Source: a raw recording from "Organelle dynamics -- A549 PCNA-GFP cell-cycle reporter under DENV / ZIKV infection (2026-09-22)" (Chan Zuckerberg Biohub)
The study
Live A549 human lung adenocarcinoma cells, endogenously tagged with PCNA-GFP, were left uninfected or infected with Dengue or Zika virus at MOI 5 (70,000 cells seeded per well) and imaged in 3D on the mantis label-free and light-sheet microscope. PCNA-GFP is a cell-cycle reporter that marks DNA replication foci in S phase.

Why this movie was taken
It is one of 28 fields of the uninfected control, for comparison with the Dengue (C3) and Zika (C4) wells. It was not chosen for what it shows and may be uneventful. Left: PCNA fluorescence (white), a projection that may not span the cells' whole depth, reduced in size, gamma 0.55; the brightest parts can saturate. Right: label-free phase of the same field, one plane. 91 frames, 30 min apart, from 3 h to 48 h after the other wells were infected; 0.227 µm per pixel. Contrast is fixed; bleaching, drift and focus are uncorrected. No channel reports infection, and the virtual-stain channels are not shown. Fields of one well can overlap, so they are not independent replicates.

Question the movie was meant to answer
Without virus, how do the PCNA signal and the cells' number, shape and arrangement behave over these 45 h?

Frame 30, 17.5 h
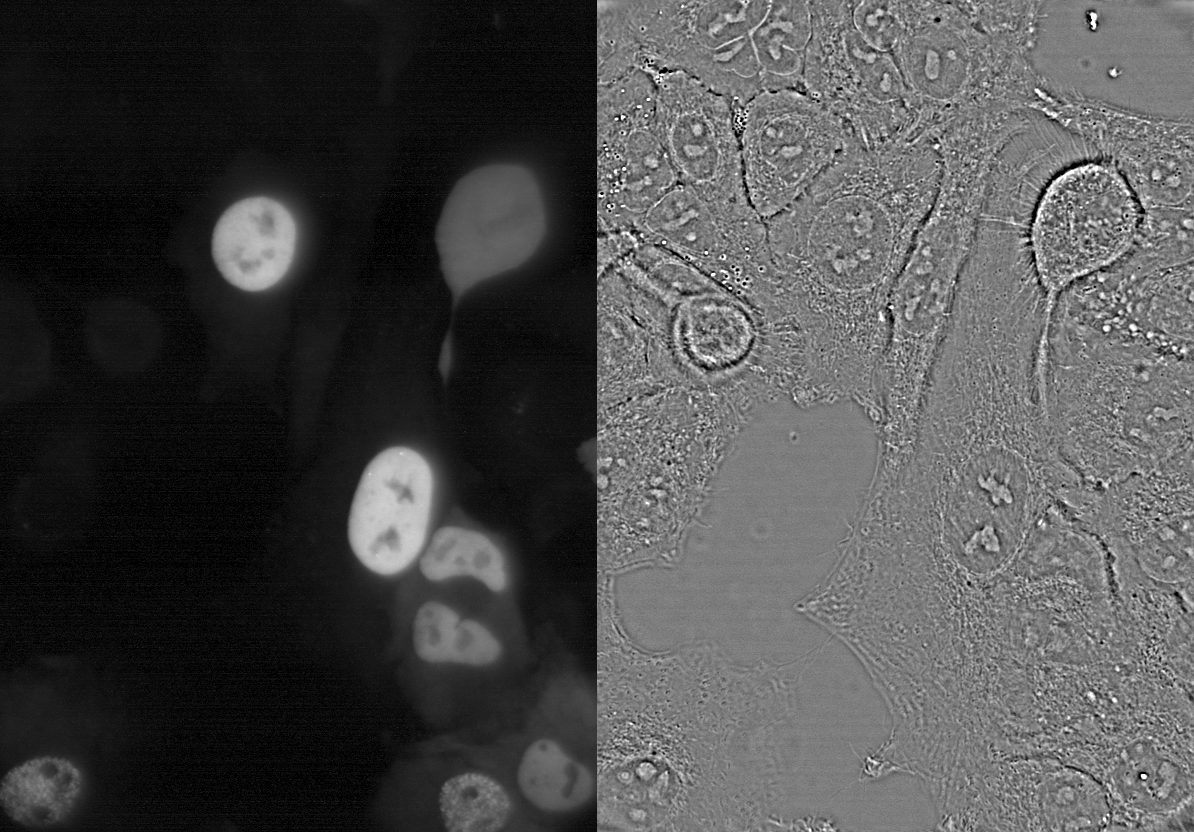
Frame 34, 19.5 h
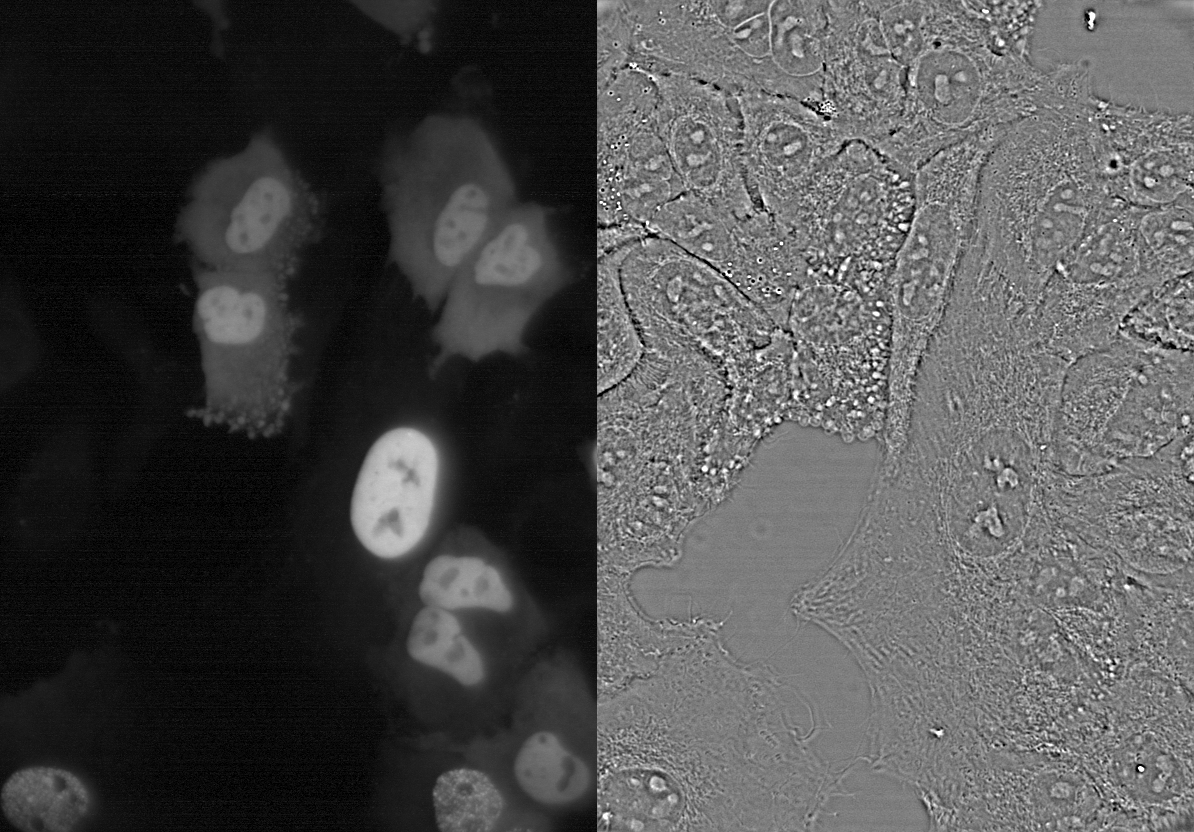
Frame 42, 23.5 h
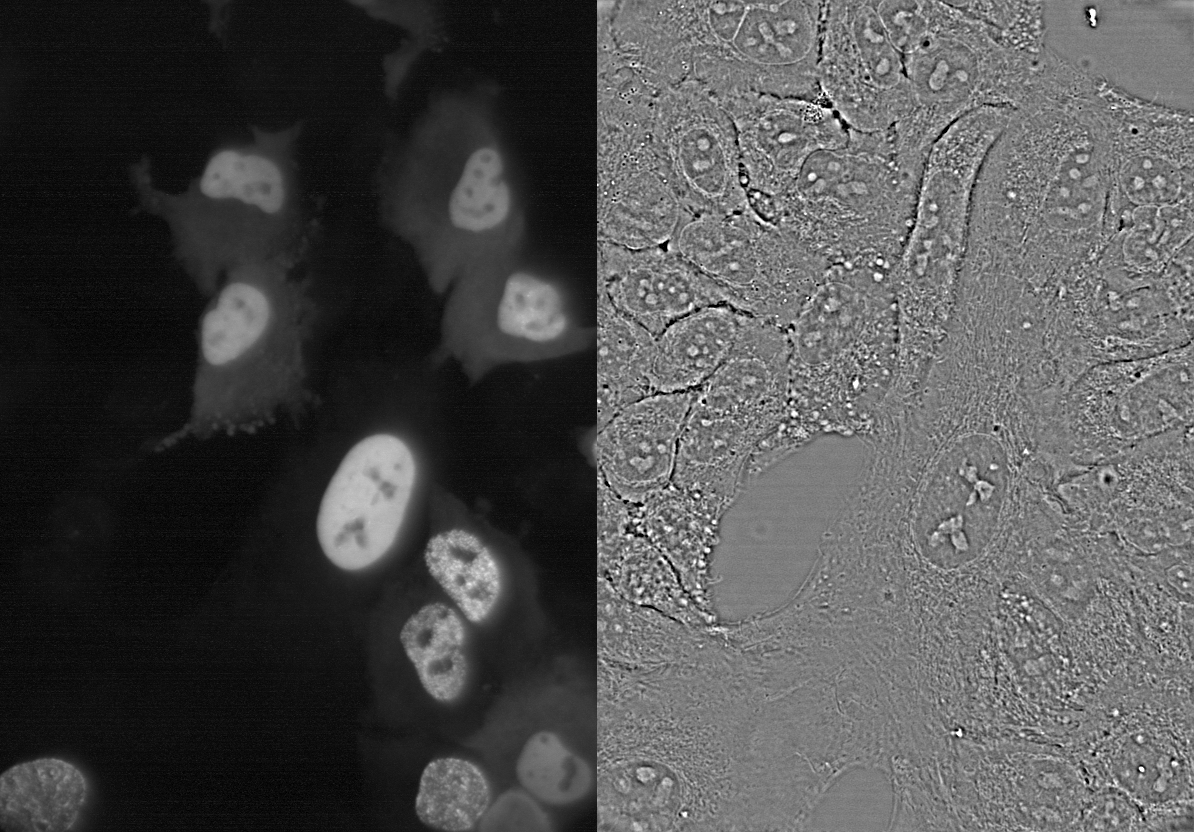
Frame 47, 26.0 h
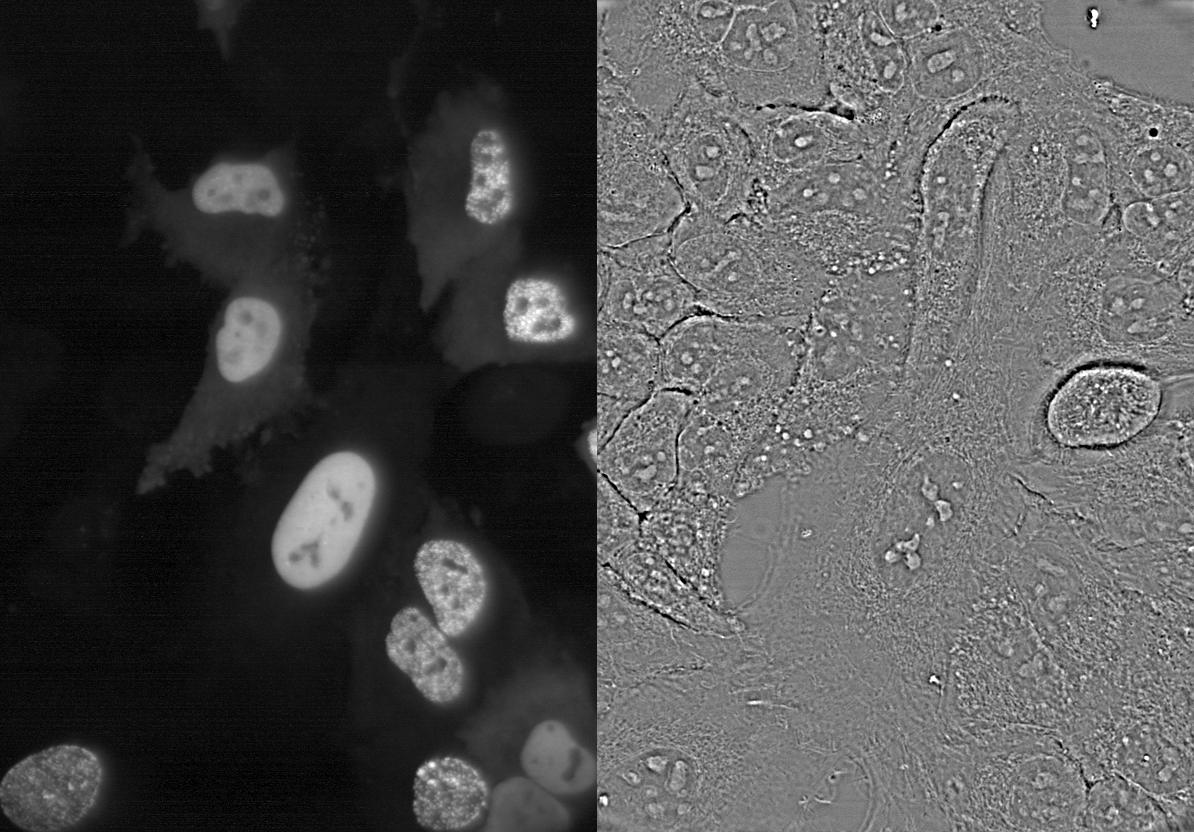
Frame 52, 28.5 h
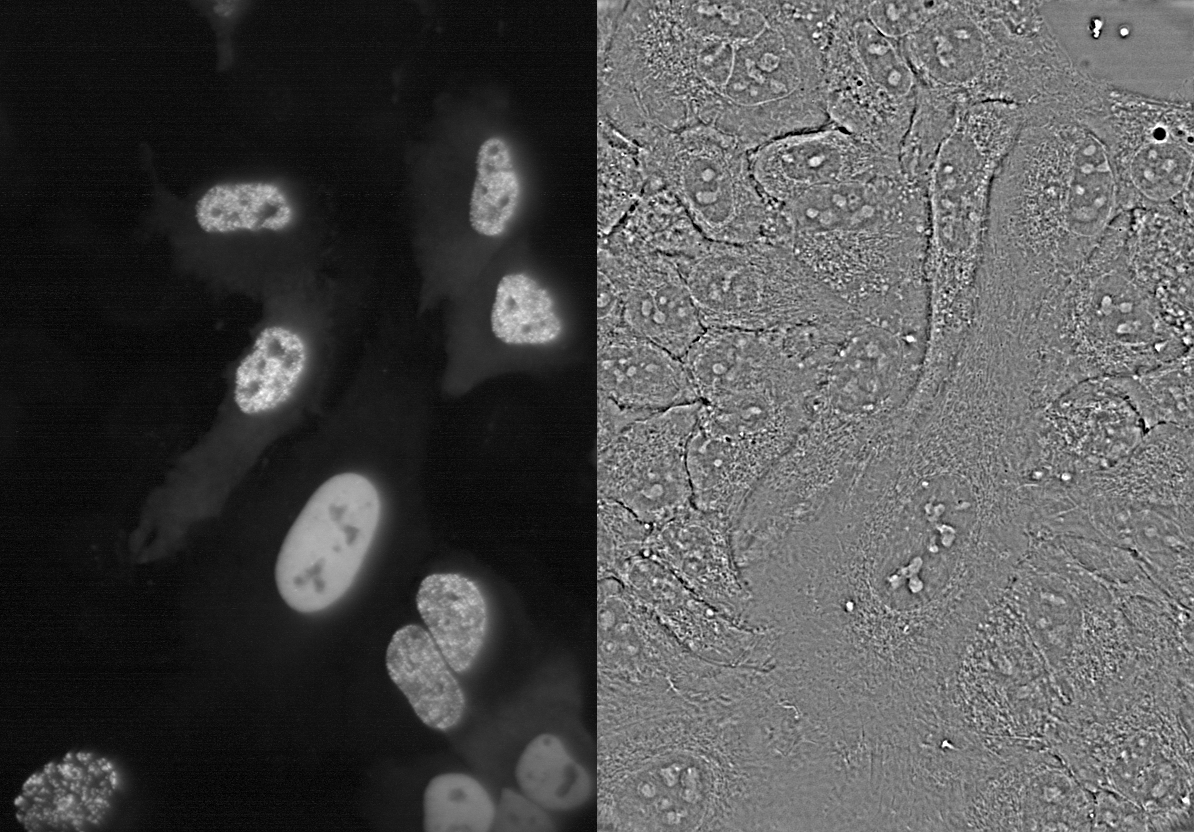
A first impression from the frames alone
Small PCNA dots persist after bulk replication, longest in the nucleus that arrests. After its coarse foci dissolve, the large nucleus keeps small sharp dots, several near the rim, at 15.5 h and still faintly at 17.5-18 h; it never divides. The vesicle-rich cell has dots at 14.5-15.5 h but looks nearly clean by 17 h and divides. The upper-left daughters carry dots at 41.5 h; the upper one still has one at 42 h and takes the longer G2 (4.5-5 h against 3 h). Lingering loaded PCNA could mark under-replicated or repairing DNA that delays mitosis. The dots are seen; the link to G2 length is a guess from very few cells.

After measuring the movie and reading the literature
Last replication dots linger briefly after S phase
In 38 of 40 cells a few tiny spots of the replication protein PCNA remained when the large ones vanished, most likely the last DNA being copied; division tended to come later where spots lasted longer, but 7 of the 8 most spot-rich cells still divided, so the spots do not by themselves mark a cell that will stop.

A cell finishing S phase shows large PCNA foci that collapse within one 30-min frame to an even glow. The first reader saw small dots left behind, longest in a big nucleus that never divided, and wondered whether unfinished DNA held it back. The markers needed to test that (EdU, damage proteins) are absent, so cause is untested.

The dots are real. In the large nucleus they number 21, 11, 6, 4, 3, 2, 2, 2, 1, 0 by half-hours from 15 h. Most later ones hold position (6 of 6, then 4 of 4; two sparse pairs do not reach significance). Projection and display cannot create such repeated dots, but can hide some; injected dots near the rim were mostly missed, so counts are minimums and rim enrichment is undecided.

They are also ordinary. Of 40 usable S-phase exits in six movies, 38 keep at least one dot in the first frame; the mean falls from 7.3 to 0.9 in an hour. All five other movies show it. This looks like the last replication sites finishing, and a 5-min 3D study scores S-phase end at the last focus (PMC3447815).

Does lingering predict late mitosis? Weakly. In 35 dividing control cells last-dot time correlates with G2 length (0.42 strict, 0.57 lenient). The shift is about one for one, and the time left after the last dot is unrelated to persistence: S phase simply ended later. Whether the last sites hold mitosis back or the S-phase end was marked too early cannot be told apart. Against even this link: first-frame count gives 0.04, the 20 cells with G2 of 3 h or more show nothing, and the strict test fails without the main movie (p 0.11).

The tie to arrest fails as a rule. Of eight control cells with three or more dots half an hour after exit, seven divided, including the most dotted of all, 3.5 h later. The two other cells not seen to divide cleared their dots within an hour, though one was followed only 8.5 h. The faster-dividing daughter kept a dot to 42.5 h, later than its slower sister.

The large nucleus swells and dims over 33 h, compatible with leaving the cycle from G2, though bleaching is uncorrected. Replication restraining mitosis, and spontaneous S-phase damage linked to p21 and G2 length, are published (PMC6039720, PMC5364389). The record reports none of this. What is left is a count of the S-phase tail in A549.

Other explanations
1. Stalled, under-replicated or repairing DNA delaying mitosis: about 12% as the main source of G2 variation.
For: the one-for-one slope is also what a causal delay would give; the main arrested nucleus keeps dots longest (1 of 38 control cells).
Against: of 8 control cells with >=3 dots half an hour after exit, 7 divided, G2 2.0, 2.0, 3.0, 3.5, 3.5, 5.0 and 7.0 h. The most dotted (40, 14, 6, 6, 4) divided at 3.5 h. Dots were still counted within 0.5 h of the mitotic frame in 6 of 35 dividing cells (strict 3 of 35). The other two cells not seen to divide (3, 1, 0 and 9, 1, 0) cleared within 1 h; one is followed only 8.5 h, so its arrest is unproven.

2. Slow progression or larger or polyploid nuclei cause both late clearing and long G2. For: dots track area. Against as sole cause: correlation stays 0.41-0.60 after controlling area (37 cells); area itself does not predict G2 in controls (0.15, p 0.38).

3. Projection, display or noise artefact: about 2% for early dots, which repeat in place. It does affect details: a projection that misses depth can hide dots or make interior dots of surface ones; gamma and saturation clip the brightest; late-G2 frames hold >=1 lenient dot in 39% and strict in 12%; rim recall is poor. Last-dot times are therefore rough.

4. The large nucleus leaves the cycle from G2 for unrelated reasons: area 8,582 to about 11,900 px and intensity 0.60 to 0.17 in 33 h fit PCNA loss on exit (PMC5464964). Inference; bleaching uncorrected.

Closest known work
Nearest: PMC3447815 (opened), live endogenous PCNA in HeLa, 3D every 5 min. Same: small foci resolve in place; S-phase end is the resolution of the last focus; G2 129 min from there. Differs: HeLa; passages read do not correlate last-focus time with G2 length. Left as new here: only a count of the tail in A549 at 30-min sampling and its rough one-for-one shift of mitosis.

PMC5364389 (opened): RPE1 mRuby-PCNA; S/G2 set at peak focus strength; endogenous S-phase damage tracks p21, and p21 correlates with G2 length (R 0.51). Same idea as the reader's guess, with damage markers, not PCNA dots.

PMC6039720 (opened): PLK1 activity appears when the bulk of PCNA foci disappear; replication restrains mitotic kinases. Same principle, by perturbation.

PMC9226383 (opened): mild aphidicolin keeps DNA synthesis going through G2 and delays mitosis; induced, not spontaneous.

PMC5464964 (opened): endogenous PCNA falls on cell-cycle exit; texture defines S/G2.

PMC12008674 (opened): PCNA-timed G2; nothing on residual dots in passages read.

PMC12316910 (opened): mitotic bypass from G2 after added DNA damage.

Only passages around search words were read in each.

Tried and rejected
- First dot count (difference of Gaussians) gave about 15 false dots per smooth nucleus; replaced by a peak-above-ring test.
- Rim enrichment: an earlier draft rejected it; the injection test shows the detector cannot judge it, so it is untested.
- Daughter-pair contrast: rejected.
- Dots as a marker of arrest: rejected as a rule (7 of 8 dot-rich cells divide).
- Extra G2 delay beyond the one-for-one shift: no support (rho -0.09 to -0.13 with time left).
- Of 47 exits, seven edge-touching or uncertain cells excluded; mitosis read by eye, +/-0.5 h.
- Checks stopped on an error; a check completes them, and a check is cited only for what printed first.
- Several thresholds were tried; p values are exploratory and cells of one well are not independent replicates.

